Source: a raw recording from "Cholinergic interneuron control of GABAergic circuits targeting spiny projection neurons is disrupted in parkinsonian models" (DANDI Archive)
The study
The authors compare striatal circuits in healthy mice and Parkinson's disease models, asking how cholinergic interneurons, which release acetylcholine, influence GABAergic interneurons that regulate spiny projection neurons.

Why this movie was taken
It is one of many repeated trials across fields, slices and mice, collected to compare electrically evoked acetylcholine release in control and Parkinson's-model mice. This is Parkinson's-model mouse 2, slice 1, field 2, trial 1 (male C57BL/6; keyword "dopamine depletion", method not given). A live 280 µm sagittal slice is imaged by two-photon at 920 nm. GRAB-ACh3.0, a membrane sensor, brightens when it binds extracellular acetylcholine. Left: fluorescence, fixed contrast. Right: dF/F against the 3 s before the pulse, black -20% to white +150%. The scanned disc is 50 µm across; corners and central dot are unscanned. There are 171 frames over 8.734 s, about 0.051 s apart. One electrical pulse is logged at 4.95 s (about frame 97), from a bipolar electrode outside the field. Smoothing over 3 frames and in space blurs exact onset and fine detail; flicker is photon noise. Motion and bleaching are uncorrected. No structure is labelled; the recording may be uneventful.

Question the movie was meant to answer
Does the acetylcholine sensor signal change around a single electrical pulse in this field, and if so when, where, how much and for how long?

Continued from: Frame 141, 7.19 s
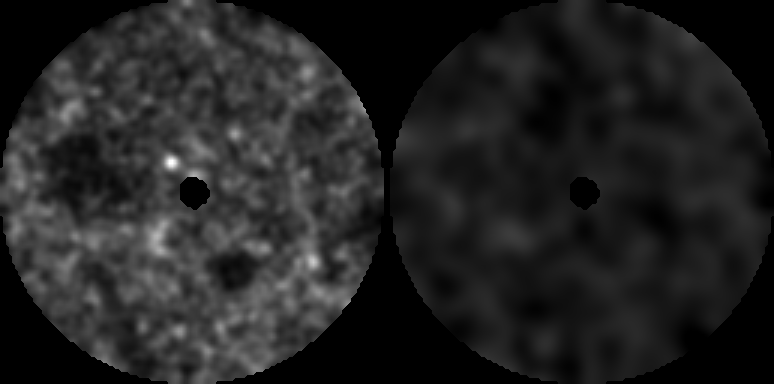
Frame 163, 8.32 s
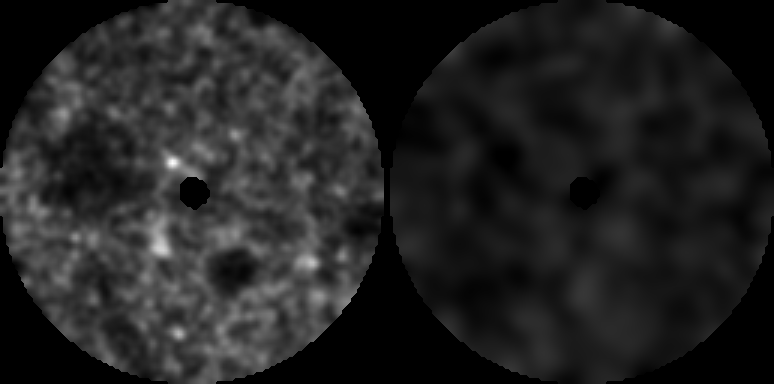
The striatal tissue stays at rest until about 3.4 s after the pulse, so this single stimulus produced one acetylcholine transient with no later release visible. Sensor dF/F now averages 3-4% below the reference and is still sliding evenly, close to the slow decline that preceded the pulse. Bleaching is therefore likelier than lower tonic acetylcholine, although a slow change of a percent or so could hide within it. The darker patches beside the unscanned centre at 7.55 s and in the neuropil above it at 7.96 s each fade by the next view, so neither marks a lasting local fall.

The soma-like gaps keep their places, and a bright cluster in the neuropil near the large probable cell body flickers without a matching dF/F rise, so it is not a convincing release site.

The cholinergic axons are probably firing sparsely or out of step again, as before the pulse. Their ability to respond shows that releasable acetylcholine persists in this Parkinson's-model tissue, but one trial cannot show whether its amount or clearance is abnormal.

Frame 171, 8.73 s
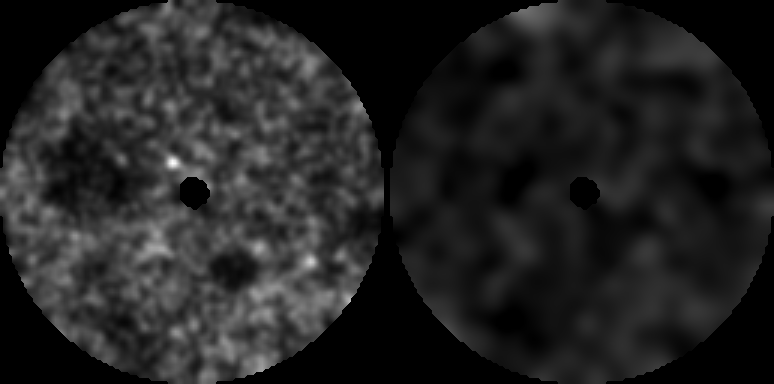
The striatal tissue ends the trial at rest, about 3.8 s after the pulse, with no second field-wide acetylcholine release. Sensor dF/F stays a few percent below the reference across most of the neuropil, on its slow downward drift. A small patch at the extreme rim above the centre brightens to roughly 30-45% in the last two samples, but that edge is among the noisier places, smoothing shares light between the two samples and the final one probably has fewer neighbours to average. Edge noise is therefore likelier than local release, though the recording stops before its decay could be tested.

Across the trial, one pulse evoked one broad acetylcholine transient: the sensor peaked at 5.03 s at about 60-75% in most neuropil, halved in roughly 0.15 s and returned to its drifting baseline by about 5.8-6 s. Many cholinergic varicosities probably released together, then acetylcholinesterase cleared the transmitter. The sensor shows neither which axons released it nor how GABAergic interneurons responded, and judging an effect of dopamine depletion needs repeated trials and control mice.

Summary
Cholinergic interneuron axons thread the striatal neuropil and release acetylcholine from many varicosities. Acetylcholinesterase and diffusion then clear it, and GRAB-ACh3.0 reports its binding with some delay. Before the pulse the sensor showed only shifting, noise-like patches on a slow field-wide decline, from about +8% at the start to -1% just before the pulse. This is probably bleaching, since a control field and other fields decline in the same way. Any spontaneous release was too sparse, steady or small to resolve. Around the logged 4.95 s pulse the neuropil brightened together, averaging 30% dF/F at 4.93 s, 60% at 4.98 s and 67% at the 5.03 s peak. This fits many varicosities releasing almost at once as the pulse recruited branching axons. The centre led the rim by about one sample, as in the control, so this is scan order and not spread. The large probable cell body brightened less, while the smaller gap rose by at least as large a fraction as its surroundings. Sensor signal then fell broadly along a single exponential, to about 44% at 5.14 s and 6% at 5.55 s, probably as acetylcholine was hydrolysed and the sensor unbound. No second field-wide release, rebound or resolvable pause followed through 8.73 s.

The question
Yes. The sensor signal changes once, broadly, around the pulse, and the movie answers this clearly for this field and trial. A faint rise at 4.88 s precedes the logged pulse, but 4.83 s is flat, so smoothing borrowed it from the next sample; exact onset within about 50 ms is unresolved. Most neuropil peaks at roughly 60-75% dF/F at 5.03 s, with a few patches above 100% and the large probable cell body near 35-40%. The signal then decays with a time constant of about 0.21 s, halving in roughly 0.15 s. It rejoins its slowly drifting baseline by about 5.8-6 s, so the response lasts about 0.8-1 s. One control field recorded the same way peaked at 57% and decayed in 0.26 s; two other fields from this mouse peaked at 53% and 64% and decayed in 0.37 and 0.25 s. These few fields show no clear difference, and any dopamine-depletion effect needs many more trials and mice.

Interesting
1. The decay is fast and nearly a single exponential, and the control field is similar, so its speed is not peculiar to this tissue. In other striatal slices, inhibiting acetylcholinesterase prolongs GRAB-ACh3.0 signals (PMC13449880, PMC10579353), so hydrolysis contributes. I am confident of the rapid fall, not of whether hydrolysis or sensor unbinding limits it here. Calibrated acetylcholine puffs or a faster sensor would measure the sensor's limit.

2. A zone about 10 by 7 µm near the rim averaged only about 23% around the peak, although its resting fluorescence was above average. Fluorescence that does not respond, such as sensor inside a cell or lipofuscin, could dilute it, or little acetylcholine may reach it. A spot of rim neuropil nearby did the reverse, staying near 60-65% at 5.19 s while the field averaged 35%. I am confident that both differ from their surroundings in this trial, but not why. Repeated trials with the field shifted, saturating acetylcholine, then staining for cholinergic axons and acetylcholinesterase, would test this.

3. No field-wide undershoot followed the response; the late baseline, 3-4% low, lies close to the drift that preceded the pulse. Elsewhere this sensor can report a fall in acetylcholine within about 0.2 s when cholinergic interneurons are silenced, and in slices some pauses depend on dopamine acting at D2 receptors (PMC9363114). Here the interneurons may not have paused, perhaps because dopamine was depleted, or tonic acetylcholine may lie below detection. I am confident there was no large dip, but not that there was no pause. Cell-attached recordings would detect pauses, and a muscarinic antagonist that blocks the sensor would reveal any tonic signal.

